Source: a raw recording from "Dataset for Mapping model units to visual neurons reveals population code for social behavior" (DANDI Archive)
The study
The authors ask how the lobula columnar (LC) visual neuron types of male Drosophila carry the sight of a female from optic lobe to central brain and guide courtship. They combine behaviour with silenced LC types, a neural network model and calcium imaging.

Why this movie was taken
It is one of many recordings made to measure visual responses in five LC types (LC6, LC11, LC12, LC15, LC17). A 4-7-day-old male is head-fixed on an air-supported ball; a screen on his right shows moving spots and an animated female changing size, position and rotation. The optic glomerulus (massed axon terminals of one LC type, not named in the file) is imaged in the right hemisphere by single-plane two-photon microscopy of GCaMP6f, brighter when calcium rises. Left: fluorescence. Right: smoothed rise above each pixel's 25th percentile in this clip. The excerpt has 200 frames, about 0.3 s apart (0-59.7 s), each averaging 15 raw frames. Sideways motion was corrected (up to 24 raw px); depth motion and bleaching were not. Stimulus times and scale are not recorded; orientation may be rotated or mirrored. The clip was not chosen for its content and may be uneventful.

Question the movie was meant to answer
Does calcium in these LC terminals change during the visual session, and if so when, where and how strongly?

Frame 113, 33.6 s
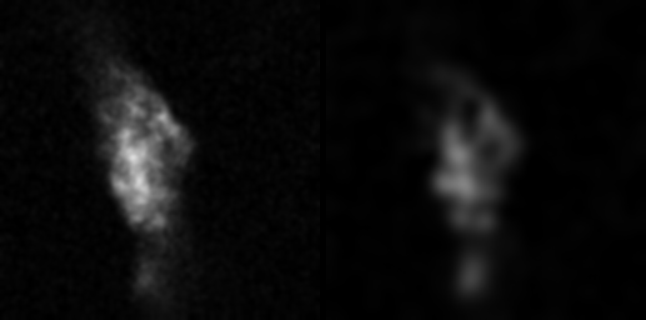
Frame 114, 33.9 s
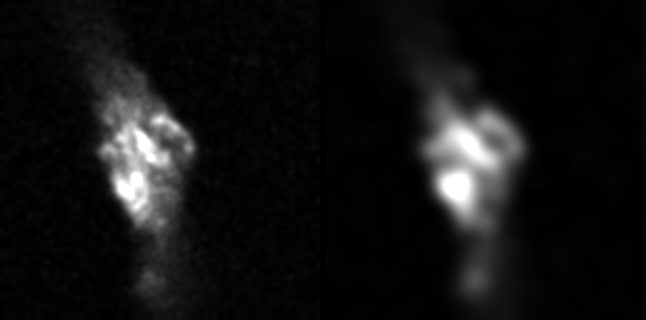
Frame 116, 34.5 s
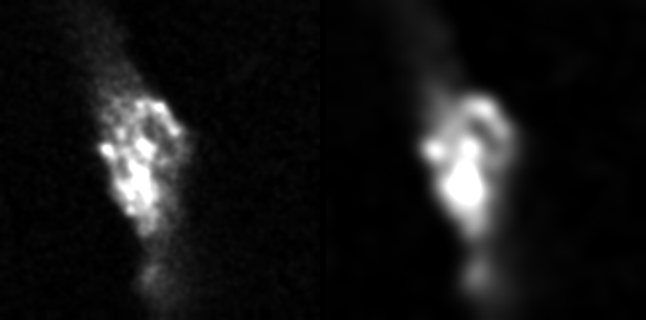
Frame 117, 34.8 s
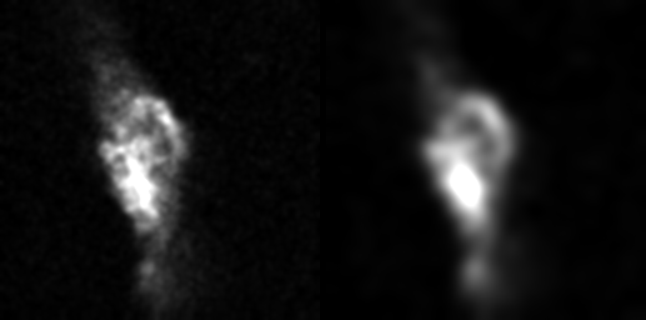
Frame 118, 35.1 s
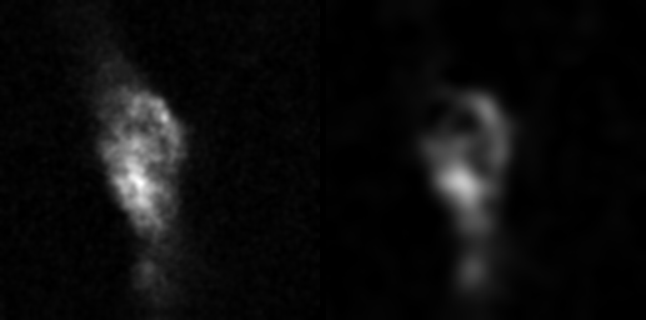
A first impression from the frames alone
The strongest rise is carried by a few terminal groups that brighten in stages. Seen: at 33.6 s the rise is broad. At 33.9 s a lower-flank cluster and an oblique mid-core band dominate. By 34.5 s the cluster has grown toward the core, a compact flank spot stands out, the band has shrunk to a spot and the top of the loop is brighter. The upper third rises much less. Known from other work: much of the retinotopic map is lost in LC glomeruli, although the LC6 glomerulus keeps a coarse one (PMC7744102). Inference: separate axon groups may have been driven one after another, for example by an object crossing their dendritic fields, or inhibition may have restrained the other terminals. If so, the summed glomerular signal would hide spatial information. The plane probably shifts slightly meanwhile, so some of the staging may be new boutons entering view.

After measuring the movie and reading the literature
Uneven, shifting calcium flash in a fly glomerulus
In one of twelve calcium flashes measured in six recordings of fly visual nerve terminals, the brightest spots changed from frame to frame, but the imaged plane shifted at the same time, so the movie cannot show that terminals fired in sequence.

The tests that would decide this finding cannot be run: there is no red reference, no second plane, no stimulus log and no unaveraged frame. What follows concerns one event in one movie.

Between 33.6 and 35.1 s the glomerulus about doubles its signal, peaking 1.08 times baseline above baseline; the next largest event reaches 0.37. Patterns learned from quiet frames cannot reproduce it (R2 0.75-0.81 against 0.97). A calcium rise is by far the simplest reading.

It is uneven. The flank spot and loop top rise about 2.6 times baseline, the upper third 0.75. But it is not carried by a few groups: 86-93% of pixels rise, and half the rise sits in about a quarter of pixels, against a third for resting fluorescence. Clipping makes the growth of the lower cluster only partly measurable.

The staging is visible. The lower mid-band peaks in frame 114, the flank spot in 115, the loop top in 116. A single fixed map with free gain leaves 6.5% of the energy unexplained, against 1.0% from noise. Yet that map explains the other 93.5%, and all four quadrants jump together in frame 114.

Were axon groups recruited in turn? The strongest evidence against assuming so comes from frame 112. Before the main jump, with the mean up only about 0.07, fine structure already departs from frame 110 (correlation 0.46, against 0.76 in frame 111), and it returns to 0.71-0.80 by frames 120-121. The stalk and loop top brighten then too. Quiet motion in this clip can change up to 46-49% of pixels in one direction within two frames. So the imaged plane probably shifted around the event. Against this as sole cause, a depth correction leaves most of the spot signals, though it is extrapolated.

Of 12 events in six movies, only this one clearly exceeds what noise does to a fixed map; 11, including this movie's own second event, do not. Those events are weaker and the cell types are unstated, so their absence is limited evidence.

I infer broad, uneven, nearly simultaneous activation seen through a moving plane, with real bouton timing differences possible. Cause and mechanism, including a crossing object or inhibition, are untested.

The source paper sums each glomerulus, and the passages read show no sub-glomerular pattern. Focal receptive fields of putative LC6 boutons within the glomerulus are in print (PMC7744102). Only the within-event ordering would be new, and it is unproven.

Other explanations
1. Axon groups recruited in sequence, for example by a crossing object (about 0.2 as main cause). For: spots rise and fall in different orders beyond noise and rigid shift; putative LC6 boutons can have focal fields. Against: 1 of 12 events; no quadrant-scale sequence; the structure shifted before the jump; stimulus and cell type unknown.

2. Plane shift alone, no calcium rise (under 0.03). Against: near doubling of the mean; not reproduced by quiet patterns.

3. Inhibition restraining other terminals (under 0.05 as demonstrated cause). Nothing here measures inhibition; the upper-left still rises 0.74 dF/F in the same frame.

4. Clipping making the lower cluster and core seem to spread (contributes, about 0.5 for that part). It cannot explain the flank spot or loop top, unclipped in frame 114.

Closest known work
Nearest: PMC7744102 (opened, passages). Figure 3-figure supplement 3 images putative LC6 boutons in the glomerulus; about 30% of maps are focal, implying fields of at most about 20 degrees; EM shows weak retinotopy. Same: terminals in one glomerulus can carry different local signals. Differs: mapped stimuli and known type there; one event of unknown type and stimulus here. Left as new: only the unproven within-event ordering.

PMC5293491 (opened, passages): responses to localized stimuli throughout a glomerular cross-section without clear retinotopy. Same: broad response. Differs: no within-event reordering in the passages read.

PMC9849133 (opened, passages): no axon topography in 12 of 20 VPN types. Anatomy only.

PMC8270923 (not opened; abstract): axon activity within Xenopus olfactory glomeruli; analogous question.

PMC9651947 (not opened; abstract): volumetric imaging of this population with a shared gain factor.

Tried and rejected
Rigid re-registration of event maps: hardly helps. Tile-wise shifts: 114-116 agreement rises from 0.39 to 0.64, where a rotated map gives 0.39 by chance. Sub-window phase correlation: up to 2.9 px, biased by brightness. Quiet-pattern reconstruction: fails in 114-116. Depth regression: incomplete, extrapolated. Noise-corrected map correlations between movies: two frames apart 0.84-0.96 in other3, other5 and other6 against 0.57-0.58 here; the other5 values rest on large noise corrections. My first draft gave that upper limit as 0.99, wrongly. Could 15-frame averaging, smoothing, edge mirroring or the excerpt produce it? Averaging can blend motion and hides order below 0.3 s; smoothing cannot create order in time; edges are far from the spots; repeats outside the excerpt were not seen.

